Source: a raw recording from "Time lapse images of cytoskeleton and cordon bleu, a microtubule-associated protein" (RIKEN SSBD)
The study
The authors ask how microtubules affect condensate formation and actin assembly by the actin nucleator Cobl (cordon-bleu) at epithelial junctions, using cell recordings and assays with purified proteins.

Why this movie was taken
It is one of a cell-free TIRF set testing for severing of preformed filaments; the others have no Cobl, or 100, 200 or 400 nM Cobl without microtubules. Grey is rabbit skeletal muscle actin (20% Alexa Fluor 488-labelled), polymerized at 0.5 µM in the chamber for 15 min, washed, and tethered to glass by inactivated (NEM) myosin. At about the start of recording the solution was replaced with 400 nM full-length mouse Cobl (unlabelled, not visible) plus taxol-stabilized microtubules (not imaged; concentration reported inconsistently). No actin monomer was added with it. Room temperature, 0.5% methylcellulose. Single field, 82 µm wide, 0.16 µm per pixel; 91 frames 10 s apart, 0 to 15 min. The paper describes 30 min of observation; whether this is an excerpt or was thinned in time is unknown. The file appears already background-subtracted; it is lightly smoothed, with fixed contrast and no bleach or drift correction. Brightness cannot be compared between movies.

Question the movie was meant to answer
What happens over time to preformed actin filaments when Cobl and microtubules are present together?

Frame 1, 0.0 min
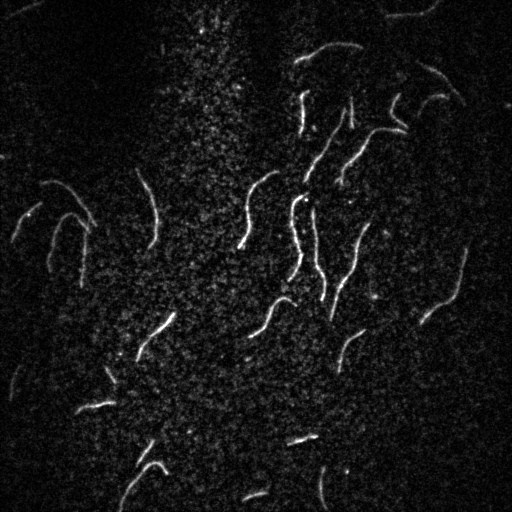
Each thin line is a preformed actin filament, a two-stranded helix of subunits with a fast-exchanging barbed end and a slower pointed end. Inactivated myosin pins the filaments to the glass at scattered points, without motor activity. With free monomer washed out, ends should tend to lose subunits, more readily once the filament has aged to ADP-actin. The added Cobl carries three actin-binding WH2 domains. In other work these nucleate filaments, and a fragment carrying them can also sever filaments (PMC4559358). Cobl and microtubules are both present but unseen, so their binding can only be inferred from what the actin does.

The experiment asks whether filaments stay intact with both present. Severing should open gaps within a filament and multiply its ends, while depolymerization should shorten it from the tips. Detachment would remove or swing whole pieces, and bleaching would dim filaments without moving their ends.

At the start, the population looks largely intact: roughly thirty filaments, about 3 to 18 µm long, run mostly unbroken through gentle bends. Growth at 0.5 µM for 15 min could plausibly give such lengths. A few filaments cross or touch, and the thicker, brighter stretches are probably overlaps or small bundles. Existing short filaments cannot be counted as Cobl's products without an earlier frame.

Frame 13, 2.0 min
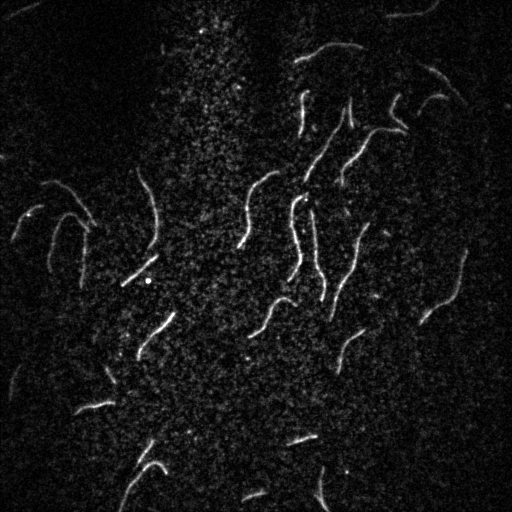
The preformed filaments are surviving their first two minutes with Cobl and microtubules: none opens a lasting gap, and nearly all keep their bends and their ends. Frequent severing would already have left internal breaks, so any cutting is rare so far. The tips are steady too. In other work, bare ADP-actin barbed ends lose roughly six subunits per second (PMC3181223), which would trim almost 2 µm by now. Residual monomer, slower-dissociating ADP-Pi subunits, end protection by Cobl, or the spontaneous pauses seen in bare filaments in that study could explain it; this movie cannot separate them.

One filament about 7 µm long is new. It is absent at the start, at full length by 0.2 min, and steady thereafter. Without added monomer, growth that fast is implausible, so it probably settled from solution and was caught by myosin. A compact actin-rich spot arrives beside it at 0.3 min, perhaps a simple aggregate. At 0.8 min a second filament, cut off by the lower field edge, lands across an existing one; a Y-shaped meeting made in one step is capture, not branching or cutting.

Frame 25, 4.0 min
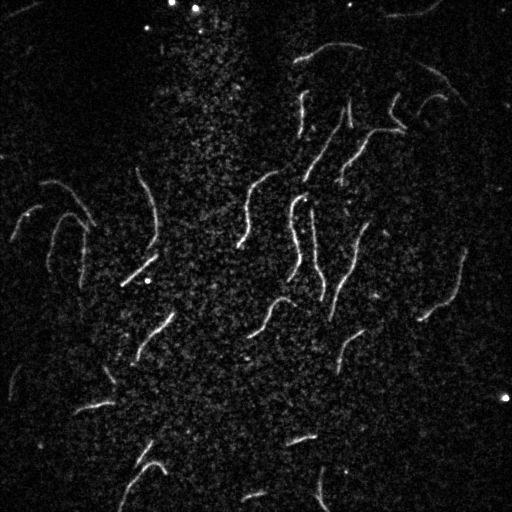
The preformed filaments stay intact through a second two-minute stretch. None opens a lasting internal gap, tip positions hold within the small drift of the field, and even short filaments keep their length. At the ADP-actin loss rate I quoted, more than 3 µm would be gone from each exposed barbed end by now. Net disassembly is therefore strongly suppressed, though protection by Cobl, residual monomer and ADP-Pi subunits remain possible causes.

What changes is the population of compact, actin-rich spots. From about 2.7 min several appear abruptly near the field edges, then stay put at constant brightness. They land away from the filaments, and no filament loses material to supply them, so they probably settled from solution rather than being cut from the tethered actin. Similar spots also settle in the companion movie in buffer without Cobl or microtubules, so simple aggregates of actin left after the wash are enough to explain them. Whether any here also hold Cobl cannot be seen. No new filament visibly grows from a spot.

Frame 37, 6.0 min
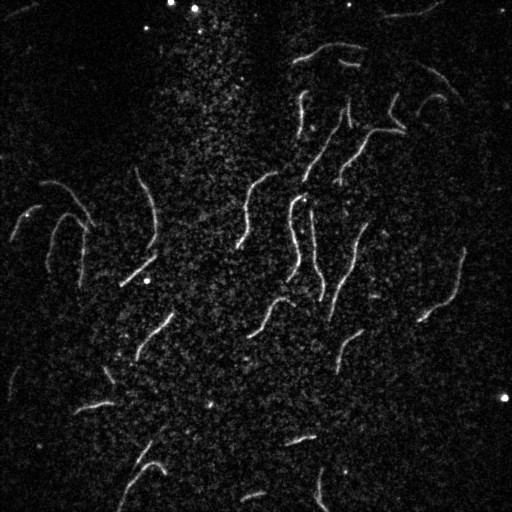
The preformed filaments remain intact at six minutes: none opens a lasting gap, and the long ones keep their bends and both ends. The shortest now make the strongest case. At the ADP-actin loss rate I quoted, a bare barbed end would have shed nearly 5 µm, enough to erase filaments only 3–4 µm long, yet several persist at almost unchanged length. Net end loss is therefore very slow, whatever the cause. Whether microtubules restrain Cobl's severing needs the matching condition without them.

A filament about 3 µm long appears beside a long curved one between 5.0 and 5.3 min, then stays put. Growing that far in 20 s would take roughly 5 µM monomer, so myosin probably caught it from solution. Its neighbour loses no length, so it was not cut from there, though it could be a fragment made elsewhere. Another compact actin-rich spot settles by 4.7 min without sprouting a filament. A faint strand near a short filament's end in the last frame is too brief to call growth.

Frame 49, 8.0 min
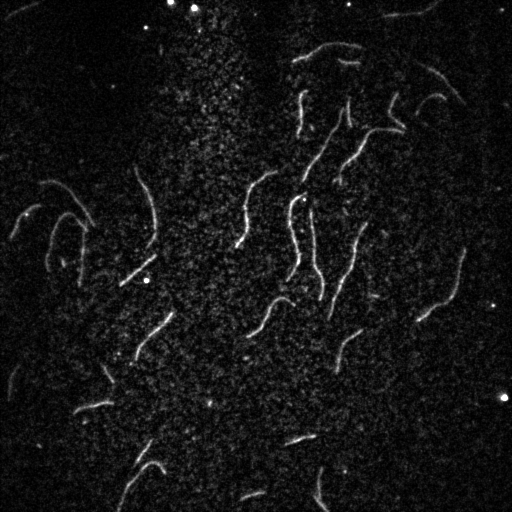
The preformed filaments stay intact and almost static through eight minutes with Cobl and microtubules. None opens a gap, detaches or visibly shortens. Any tip shift is below about half a micrometre in these two minutes, which puts net loss under roughly 1.5 subunits per second, well below the bare ADP-actin barbed-end rate. The 3 µm filament caught at about 5.3 min also keeps its length, though at that rate it would have lost over 2 µm. Bends held by myosin persist without breaking, so curved stretches are not being cut preferentially.

The surface still collects actin from solution. A rod only about 1.3 µm long appears in one 10 s step at 7.8 min, inside the arch of a looped filament. The loop loses no length, so it did not supply the rod, which was probably caught ready-made. Several compact actin-rich spots also land between about 6.7 and 7.5 min and sprout nothing. The faint strand seen near a short filament's end at 6.0 min is gone by 6.3 min, so it was probably a loosely held filament passing close to the glass, not growth. Cobl's severing is either weak or restrained here; this movie alone cannot credit the microtubules.

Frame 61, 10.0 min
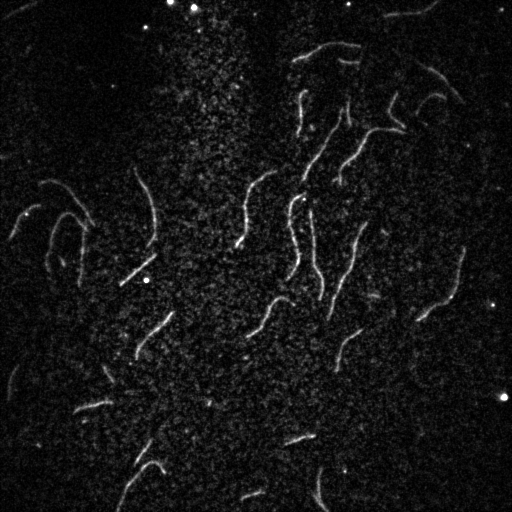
The preformed filaments still neither break nor visibly disassemble at ten minutes. No gap opens, and their tips stay put within drift and blur, including those of filaments only 3–4 µm long. At the bare ADP-actin rate, one exposed barbed end would by now have lost more than 8 µm.

This weakens one of my explanations. In other work, actin inside a filament releases its phosphate with a half-time of about two to six minutes, and far faster at the barbed end (PMC3181223), so most subunits should now be ADP-actin. Persistent ADP-Pi is therefore less likely than residual monomer, end protection or spontaneous pausing. Cobl need not be the protector: in the companion movie in buffer without Cobl, a long filament also keeps most of its length.

The filaments are fading along their length, by about a fifth on average since the start. Central filaments lose about a quarter while several peripheral ones barely change. Unmoved tips and stronger fading toward the centre fit bleaching under uneven illumination better than subunit loss. One small actin-rich spot settles away from the filaments at 9.2 min and sprouts nothing.

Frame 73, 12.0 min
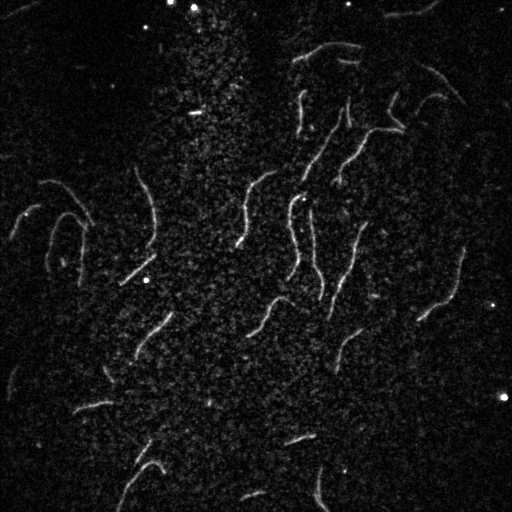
The tethered filaments remain intact at twelve minutes: none opens a gap, and even the shortest keep their length within drift and blur. So there is still no visible severing or end loss with Cobl and microtubules present.

The one clear event is another arrival. A straight actin segment about 2 µm long appears between 11.3 and 11.5 min, about 13 µm from the nearest tethered filament, then stays put at constant length. Growing that far in one 10 s step would take about 6 µM monomer and should have continued, so myosin more likely caught it ready-made. It could be a fragment from outside the field, but no filament in view supplied it. It outshines every tethered filament, typically by about 2.5-fold. Bleaching has cost those filaments only about a quarter of their signal, so freshness alone cannot explain the difference; a small bundle of two or more filaments is more likely, although uneven illumination could contribute.

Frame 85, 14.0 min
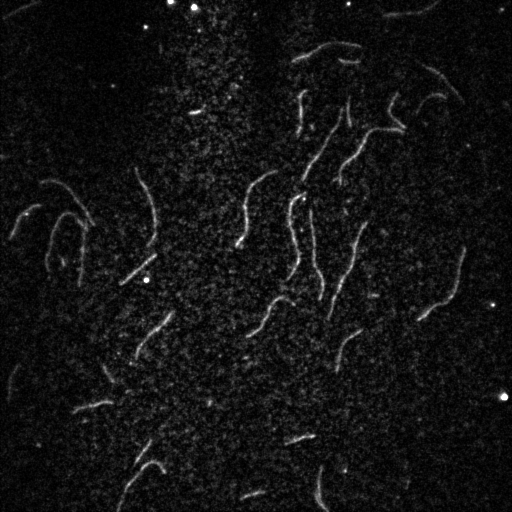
The tethered filaments stay unbroken through 14 minutes. None opens a gap, and the ends of even the shortest hold their positions. At the bare ADP-actin rate I quoted, a barbed end would by now have lost more than 11 µm, more than the whole length of many filaments here. The nearest thing to damage is local: on two long central filaments a short stretch fades faster than the rest, to a little over half of its starting share, while staying continuous. This could be uneven bleaching, loss of one filament from a pair, or an early stage of a break.

A balance with leftover monomer would need free actin to stay near the critical concentration, roughly 0.1 µM (PMC3181223). End protection is an alternative, but a long filament in the companion movie in buffer without Cobl also keeps most of its length, so I would not credit Cobl. Myosin anchors or the pauses known in bare filaments could be enough.

The segment captured at about 11.5 min keeps its position and length and dims by only about a tenth, near 12.5 min, before levelling. At 13.8 min a faint segment about 1.5 µm long appears in one step, over 13 µm from any filament, so it too was probably caught from solution.

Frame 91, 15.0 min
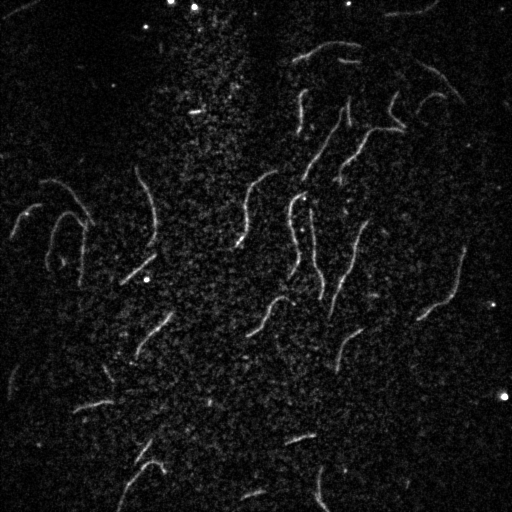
The tethered filaments end the recording intact: none opens a lasting gap or measurably shortens in this last minute. A few lightly held ends shift slightly sideways, as on two long central filaments, but without progressive loss. They are probably thermal movements between myosin anchors. The faint segment caught at 13.8 min also persists at constant length.

With roughly 280 µm of filament watched for 15 min and no clear break, visible severing is probably below about 0.7 breaks per 1000 µm of filament per minute. In the companion movie with 400 nM Cobl alone, the same kind of tethered filaments open about 16 gaps in some 216 µm, near 5 per 1000 µm per minute, and many widen. So cuts do become visible on this surface, and their absence here is informative.

Cobl with microtubules therefore leaves preformed actin much more stable than Cobl alone. Microtubules might restrain severing by binding Cobl, but these are single fields and neither protein is seen. In the Cobl-alone movie most gaps appear only after about 10 min, and the two thinned stretches here have faded to about half without parting. A delay rather than a block remains possible, because behaviour after 15 min is not shown.

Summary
Preformed actin filaments, pinned to glass by inactivated myosin, stayed intact for 15 min with Cobl and microtubules present. A severing protein should open gaps and multiply ends, while depolymerization should shorten filaments from their tips. Roughly 280 µm of filament showed neither: bends, continuity and tip positions held within drift and blur, even in filaments only 3–4 µm long. Most well-resolved filaments changed length by no more than about 0.5 µm, a net loss below roughly 0.2 subunits per second. In other work, a bare ADP-actin barbed end loses about six per second (PMC3181223), or over 12 µm in that time. The only local change was on two long central filaments, where a short stretch faded to about half of its starting share without parting.

The visible additions probably came from solution. A 7 µm filament settled by 0.2 min, one crossing the field edge at 0.8 min, a 3 µm one at 5.3 min, a 1.3 µm rod at 7.8 min, a bright 2 µm segment at 11.5 min and a faint 1.5 µm one at 13.8 min; none visibly grew or shrank afterwards. Compact actin-rich spots landed at intervals, several from about 2.7 min, and sprouted no lasting filament. Filaments dimmed by about a quarter, more in the centre, which fits bleaching.

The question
With Cobl and microtubules present, preformed filaments persist without visible severing or net disassembly. The matching 400 nM Cobl movie without microtubules gives this meaning: by the same measure its filaments opened about 16 gaps in some 216 µm, against none here. That supports microtubules restraining Cobl's severing, perhaps by binding it. It is one field per condition, and both proteins are unseen, so the movie alone cannot show that Cobl was active or reached the filaments. With Cobl alone most gaps appeared only after about 10 min, so a delay rather than a block, and events after 15 min, remain possible.

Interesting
First, filament ends barely lose actin after the monomer wash. This probably does not need Cobl or microtubules, because a long filament in the buffer-only movie also kept most of its length. Residual monomer, myosin anchors, or the pauses that bare filaments develop within about 10 min (PMC3181223) could explain it. Measured free actin, fewer anchors and a microtubule-only wash would separate these.

Second, compact actin-rich spots settle, persist and sprout no lasting filament. Similar spots settle in buffer without Cobl, and the brightest kind is nearly absent with Cobl alone, so simple aggregates are more likely than Cobl–actin condensates. Labelled Cobl and tubulin, spot bleaching, and added monomer would test this.

Third, the segments captured at 0.2 and 11.5 min are brighter than any tethered filament, too bright for the second to be explained by escaping bleaching alone. They could be small bundles or lie in stronger illumination; the other arrivals are not unusually bright. Short pieces arriving late could be fragments of unanchored actin cut in solution, but so few captures show no trend. Calibrated brightness, and lengths of free filaments sampled over time with and without Cobl or microtubules, would decide.

